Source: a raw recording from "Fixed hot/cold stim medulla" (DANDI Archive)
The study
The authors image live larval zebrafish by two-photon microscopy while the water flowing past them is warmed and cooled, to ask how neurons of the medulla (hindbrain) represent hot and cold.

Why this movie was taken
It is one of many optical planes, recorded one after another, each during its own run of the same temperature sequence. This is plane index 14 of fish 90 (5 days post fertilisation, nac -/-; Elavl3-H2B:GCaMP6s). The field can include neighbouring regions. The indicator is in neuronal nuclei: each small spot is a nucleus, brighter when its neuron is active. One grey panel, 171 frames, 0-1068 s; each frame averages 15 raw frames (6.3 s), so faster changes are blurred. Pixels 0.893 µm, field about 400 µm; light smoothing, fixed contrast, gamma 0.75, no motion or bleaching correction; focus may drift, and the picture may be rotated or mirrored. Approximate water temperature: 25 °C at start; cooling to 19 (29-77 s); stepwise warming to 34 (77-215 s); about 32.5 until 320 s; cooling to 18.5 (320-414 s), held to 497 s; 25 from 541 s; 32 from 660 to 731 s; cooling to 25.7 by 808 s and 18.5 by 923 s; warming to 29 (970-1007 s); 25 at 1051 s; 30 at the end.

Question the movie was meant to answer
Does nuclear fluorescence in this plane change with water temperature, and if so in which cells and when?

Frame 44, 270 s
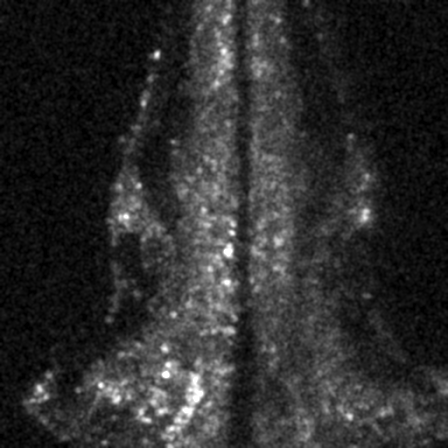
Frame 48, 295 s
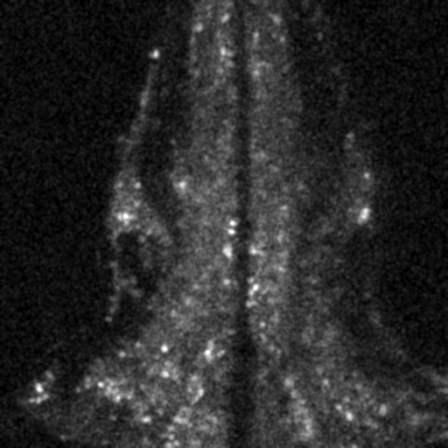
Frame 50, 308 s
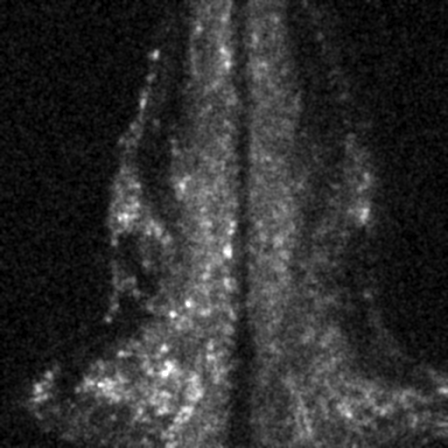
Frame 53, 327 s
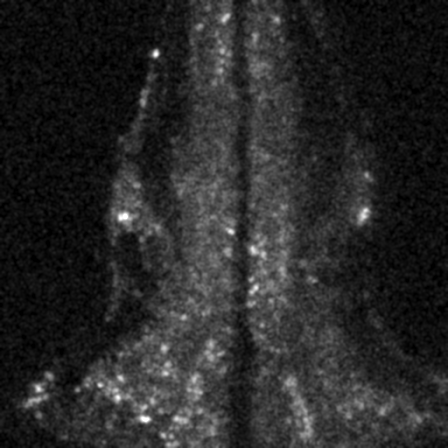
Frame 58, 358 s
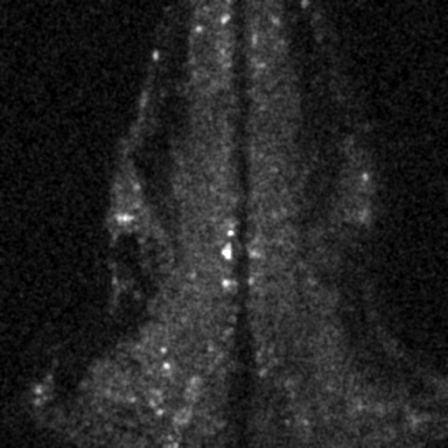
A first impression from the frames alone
Left and right hindbrain trade activity in heat, with the swings absent or undetected in cold. Shown: the oblique band and midline group of one side are bright while those of the other are dim, and they exchange repeatedly between about 245 and 333 s, again at 735-741 s. The strips keep nearly the same form across several swaps. No such swaps are evident in the cold views. Established: an anterior hindbrain turning circuit alternates faster in warm water [PMC10171858]. Inference: these bands may belong to that circuit or be its followers, and temperature may gate the amplitude as well as the pace of alternation.

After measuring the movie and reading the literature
Hindbrain sides take turns in warm water
In one young zebrafish, matching areas on the two sides of the hindbrain took turns brightening in one of two hot periods and during some warming and cooling; in steady cold these swings were small, but this was not equally clear in every area or in the neighbouring image plane.

What cannot be tested comes first. There is no tail or eye trace, no atlas match and no raw-rate signal, so neither the circuit nor the cause is established, and only one fish shows the pattern.

The swaps themselves are real. From 207 to 333 s, bands and near-midline areas lean together to the right five times and to the left three times. Without any common-signal removal, left and right bands correlate at -0.59 and midline areas at -0.72 (p = 0.051 and 0.004). I drew the areas from this period, so the cleaner check is 136-205 s, before the reader's window: -0.55 and -0.71 plain, -0.74 and -0.84 with common signal removed (p = 0.001 and 0.003). Removal can create negative values, and p values are uncorrected.

Averaging 15 raw frames cannot produce opposite-sided swings, but can alias or shrink fast ones. The display clips 0.04% of pixels. Sideways tissue shift correlates with the band difference (-0.57 and -0.46, and -0.35 in plane 15's second hot period), yet measures about 0.2-0.3 px and was +0.12 in plane 15's first hot hold. Motion is unlikely but not excluded.

Heat is not a switch. In the second hot hold both sides rise together (+0.70, +0.63), and opposition returns during cooling. Some appears at 25 °C. Shared swing is about 12% of brightness at 136-325 s and about zero in both cold holds, but 4% in the first brief cold dip, close to the 5% of the second hot hold. In the second cold hold the midline still shows -0.50 and the unfiltered band index varies more than in the second hot hold. Plane 15 supports opposed bands in both hot holds (-0.63 each), but shows -0.76 in cold, and its midline opposition vanishes without common-signal removal. Two other fish show no clear match, at planes that may miss these areas.

The layout resembles the known oscillator with rostral clusters of opposite sign (PMC5608914). My opposite-sign spot supports this only weakly: it is left-sided, changes sign at 136-205 s and fails in plane 15.

The nearest paper, PMC10171858, finds ARTR activity falling with steady warming. Larger swings in acute warmth would be the new part, but heat-evoked turning, drift and few slow cycles per cold hold remain open. Tail and eye recordings at raw frame rate would decide.

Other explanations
Shares below, with the best explanation, sum to 100%.
1. Heat-evoked swims or struggles to alternate sides, without a self-sustained oscillator: 25%. For: PMC12151342 reports stronger, more frequent swimming under warm fluctuations. Against: swaps continue through some 80 s near 32.5 °C. Not tested: no tail record.
2. Eye-movement network (saccade generator, integrator) without the turning network: 12%. For: gaze-tuned maps look similar. Not tested: no eye record.
3. Tissue roll or focus shift: 8%. For: shift-band correlations of -0.57 and -0.46, and -0.35 in plane 15's second hot period. Against: shifts of 0.2 px, +0.12 in plane 15's first hot hold, and a compact spot of opposite sign within one side. Turning itself could move the tissue.
4. Other bilateral circuit: 5%.
Separate question, why cold swings are small: depth drift, few slow swaps per hold, or temperature-dependent indicator brightness or kinetics, rather than circuit amplitude: about 40%. For: band results in cold are mixed, drift differs, and published alternation slows in cold. Against: at matched drift the midline swings are about three times larger at 25 °C. Blurring by 6.3 s frames cannot remove slow swings, but can shrink or alias fast ones in heat.

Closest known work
Nearest: PMC10171858 (opened), ARTR at 18-33 °C. Same: left-right alternation changed by temperature. Differs: steady temperatures, deconvolved spikes; warming speeds alternation while mean activity falls and the inactive state grows. Here fluorescence swings are larger in warm than in held cold water, in one fish, under a changing temperature.
PMC5608914 (opened): antiphase rhombomere 2-3 stripes, opposite-sign rhombomere 1 clusters, about 20 s. Differs: no heat in the passages read.
PMC4841782 (opened): defines the ARTR and other turning-tuned areas. Differs: no heat in the passages read.
PMC12803470 (opened): Markov states fitted to published ARTR recordings at 18-33 °C.
PMC12151342 (opened): warm fluctuations and swimming; no bands in the passages read.
Left as new: only the acute warm-versus-cold contrast in swing size, and the loss of opposition in a second hot hold. Both rest on one fish.

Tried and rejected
Not possible here: raw-rate traces, atlas mapping, tail or eye direction, single-cell segmentation of the lost planes. Registration and duplicate checks: no splice or jump explains the swaps. Antisymmetric components: mirror r = -0.52 in this movie, near zero in the others; split halves agree for most components, so that test is not specific and is not used. Mirror-pair maps: opposition near the midline and bands in this movie and plane 15, scattered patches in the other fish. One failed script. Rejected: heat alone sets alternation (second hot hold is two-sided). Rejected: swings are wholly absent in cold (midline -0.50 here, bands -0.76 in plane 15). Withdrawn from my first draft: matched drift gives the same answer for every area; it does for the midline, not for the bands in the second cold hold.

